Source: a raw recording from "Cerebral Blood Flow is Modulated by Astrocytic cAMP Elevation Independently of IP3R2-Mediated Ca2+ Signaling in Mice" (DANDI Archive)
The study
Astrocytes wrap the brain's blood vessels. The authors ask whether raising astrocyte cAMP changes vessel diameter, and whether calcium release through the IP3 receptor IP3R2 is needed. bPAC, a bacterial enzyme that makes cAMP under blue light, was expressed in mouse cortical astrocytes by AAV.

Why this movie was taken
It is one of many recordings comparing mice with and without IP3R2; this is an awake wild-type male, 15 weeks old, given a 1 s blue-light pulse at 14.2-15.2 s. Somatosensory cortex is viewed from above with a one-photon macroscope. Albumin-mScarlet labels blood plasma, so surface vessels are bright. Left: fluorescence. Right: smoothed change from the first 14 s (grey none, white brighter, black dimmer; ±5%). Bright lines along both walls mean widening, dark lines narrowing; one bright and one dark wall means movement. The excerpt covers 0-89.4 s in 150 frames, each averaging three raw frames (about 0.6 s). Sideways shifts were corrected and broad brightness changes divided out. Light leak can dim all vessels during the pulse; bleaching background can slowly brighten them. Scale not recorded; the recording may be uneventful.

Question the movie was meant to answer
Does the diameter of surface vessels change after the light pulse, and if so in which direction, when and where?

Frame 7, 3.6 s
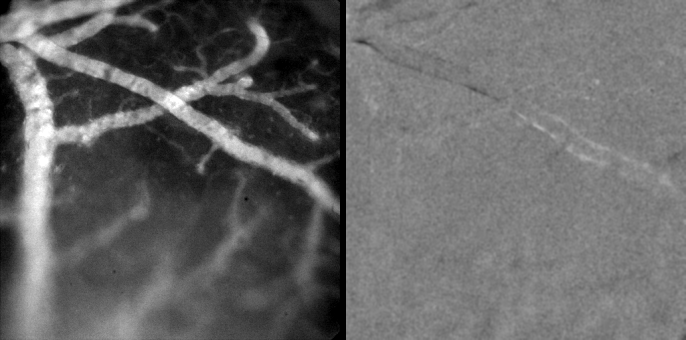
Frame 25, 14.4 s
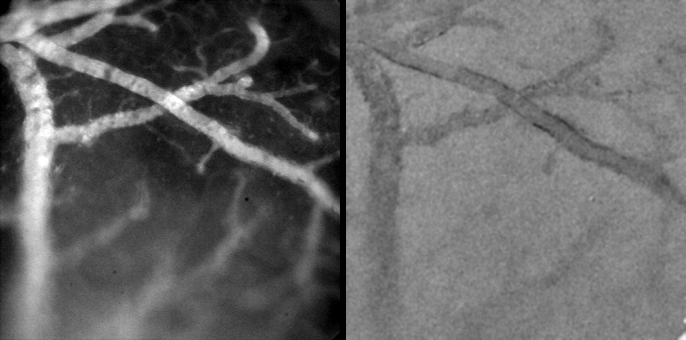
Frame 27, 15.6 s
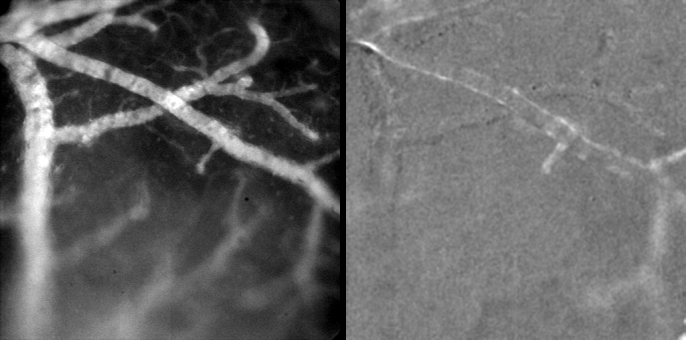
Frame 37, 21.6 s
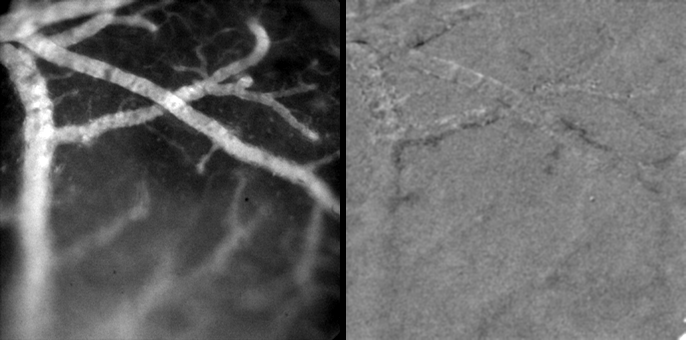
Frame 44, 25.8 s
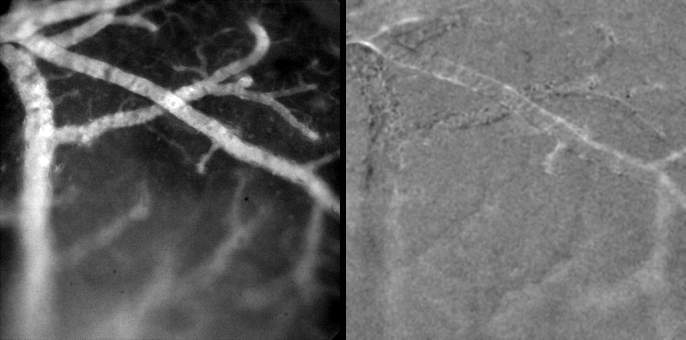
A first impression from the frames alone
Abrupt arterial widening as the light pulse ends, about a second after light onset. Seen: the artery has dark, narrowed wall lines at 14.4-15.0 s and bright lines by 15.6 s, along its whole length and within one or two frames. The notes measure about 2-3% narrow to 4% wide by 16.2 s. Established: astrocyte cAMP must pass through downstream signalling before smooth muscle relaxes, so about 1 s is short. Inference: a fast astrocyte-to-muscle route, a light-evoked sensory or arousal response, or a direct light effect could each do this. The notes report the same timing in other recordings of the set, including one mouse without IP3R2, so an IP3R2-independent or opsin-independent cause deserves a look. Other swings in this recording are as steep, so chance is not excluded in this trial alone.

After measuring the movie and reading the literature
Brain arteries widen as the light flashes
Surface arteries of the mouse brain widened within about one to two seconds of a blue flash in 5 of 6 recordings, including one mouse lacking the calcium-release channel IP3R2, but the same laboratory has already reported light-evoked widening in mice with no light-sensitive protein, so the flash itself may be the cause.

The tests that would identify the cause (mice without bPAC, trials without light, shielded eyes, a filmed body) could not be run; no such movie was available. What follows separates what is seen from what is inferred.

Seen. In the main movie the presumed artery was 1.5-2% narrow before and during the flash and 2.9%, then 4.7% wide in frames 27 and 28, with both walls moving outward and its two veins flat. The rise falls 0.8-1.8 s after light onset. The narrowing began before the light. Alone, this step is unremarkable: 5-10% of other moments in the clip do as well, and two later swings reach 13%.

The set makes the case. Five of six recordings, including the only knockout, widen by 5% or more at the pulse; 422 does not clearly. Only 402 and knockout 425 stand out individually with either baseline. Pooled over the four subjects that must be distinct, chance alignment has p = 0.000005 to 0.00003, and 0.0003 to 0.003 in wild types. Simulated light haze, put through a similar division and rounding, alters width by at most 0.35%, so leak and processing did not produce it; three-frame averaging only limits the timing. Two large or thin-walled vessels I did not count as arteries also widened by 2-3%, so strict arterial specificity is not shown in every movie.

Inferred. The nearest known result is from the same laboratory: awake mice without any opsin, with the same plasma label, thinned skull and a blue LED, showed arteriole widening no smaller than opsin mice, ascribed to seeing the light and startling (PMC10487464). Intense blue light can also relax arterial muscle directly in naive animals (PMC5290324). I put an opsin-independent cause at 80%, of which startle 62% and direct light 18%, and bPAC-made cAMP as the main cause at about 10%. My own evidence for a flinch is weak: image displacement at the pulse is slightly raised over six recordings (p = 0.012), not significantly in wild types (p = 0.06), and not in the main movie. The ranking therefore rests mainly on the published control.

The first reader's observation is right for timing and place, and the suspicion of an IP3R2- or opsin-independent cause is reasonable; the former rests on one knockout recording, the latter on print alone. The source paper was not reachable; its record announces a flow response independent of IP3R2 and lists control mice. What remains new is small: the early onset after a 1 s flash in bPAC mice. A slower effect of cAMP is neither shown nor excluded.

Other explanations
Direct photodilation of arterial muscle, about 18%. For: blue light dilates surface arterioles but not veins in naive mice, with a fall in muscle calcium. Against: that was fibre light with a threshold of about 12.5-25 mW/mm2; the laboratory's earlier LED was about 3 mW over about 2 x 2 mm. Light power here is unknown to me.

Astrocyte cAMP from bPAC as the main cause of this early step, about 10%. For: bPAC is present and the study's title claims cAMP modulates flow. Against: opsin-free mice show a light response. A contribution, or a slower cAMP effect, is neither shown nor excluded; mean width about 14-55 s minus baseline ranges from -3.3% to +2.7%.

Chance alignment with spontaneous vasomotion, about 8% as the explanation of this trial's step and under 1% for the set. For: four recordings were narrow before the pulse; 422 fits a rebound fully (z 0.2). In 397, 402, 420 and 422, 22-58% of later 10 s windows reach as high a peak. Against: pooled tests; matched-start comparison z 1.75-7.0 in the other five, with only 6 matches for 420.

Light-leak, focus, registration or averaging artefact, under 2%: haze simulation at most 0.35%, most veins flat.

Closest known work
Nearest: PMC10487464 (opened; same laboratory). Same: awake mice, thinned skull, albumin-mScarlet, macroscope, blue LED, arteriole widening, equal in opsin-free controls, startle by seen light proposed. Differs: Gq opsin, 3 s pulse, no IP3R2 knockout in that test. Left as new: only a 0.8-1.8 s onset after a 1 s flash in bPAC mice, and its presence in one IP3R2 knockout.
PMC5290324 (opened). Same: blue light alone dilates arterioles, not veins. Differs: intense fibre light; direct muscle effect; blocked by isoflurane.
PMC12554215 (opened): astrocyte photoactivated cyclase; flow +1.5% (p = 0.07, wild type) after 10 min red light under anaesthesia; no second-scale latency.
PMC6981284 (opened): astrocyte cAMP peaks at about 33 s of noradrenergic stimulation and is undetectable after an air puff; bPAC makes cAMP directly, so this is no test.
PMC9606131, PMC12698288 (opened): plasma labels; whisker hyperemia in the first.
PMC3681769 (abstract only): blood-flow responses persist in IP3R2 knockouts.

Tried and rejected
Not all non-artery traces were flat. In 398 the large vessel first labelled vein rose +3.0% (p 0.09) and swings with the artery, so its identity is uncertain; I left it out of the control veins and of the artery mean. In 420 the veins rose +0.5% and +0.9%; in 425 a thin-walled vessel (A3) rose +1.9% (p 0.007) and was left out of the artery mean. The remaining veins were within 0.7%. My first submission gave +/-0.7% for all; that was too tidy. Vessel choice was by morphology and reactivity, not blind.
Subject groups: the first pooled test assumed five subjects; only four must be distinct, so it was rerun.
With the longer baseline, no recording but 402 and 425 is below p = 0.05, and 422 is negative.
Motion: the single-movie z scores looked stronger than the pooled test. The first motion script failed (end of).
A lasting widening after the pulse was not consistent.

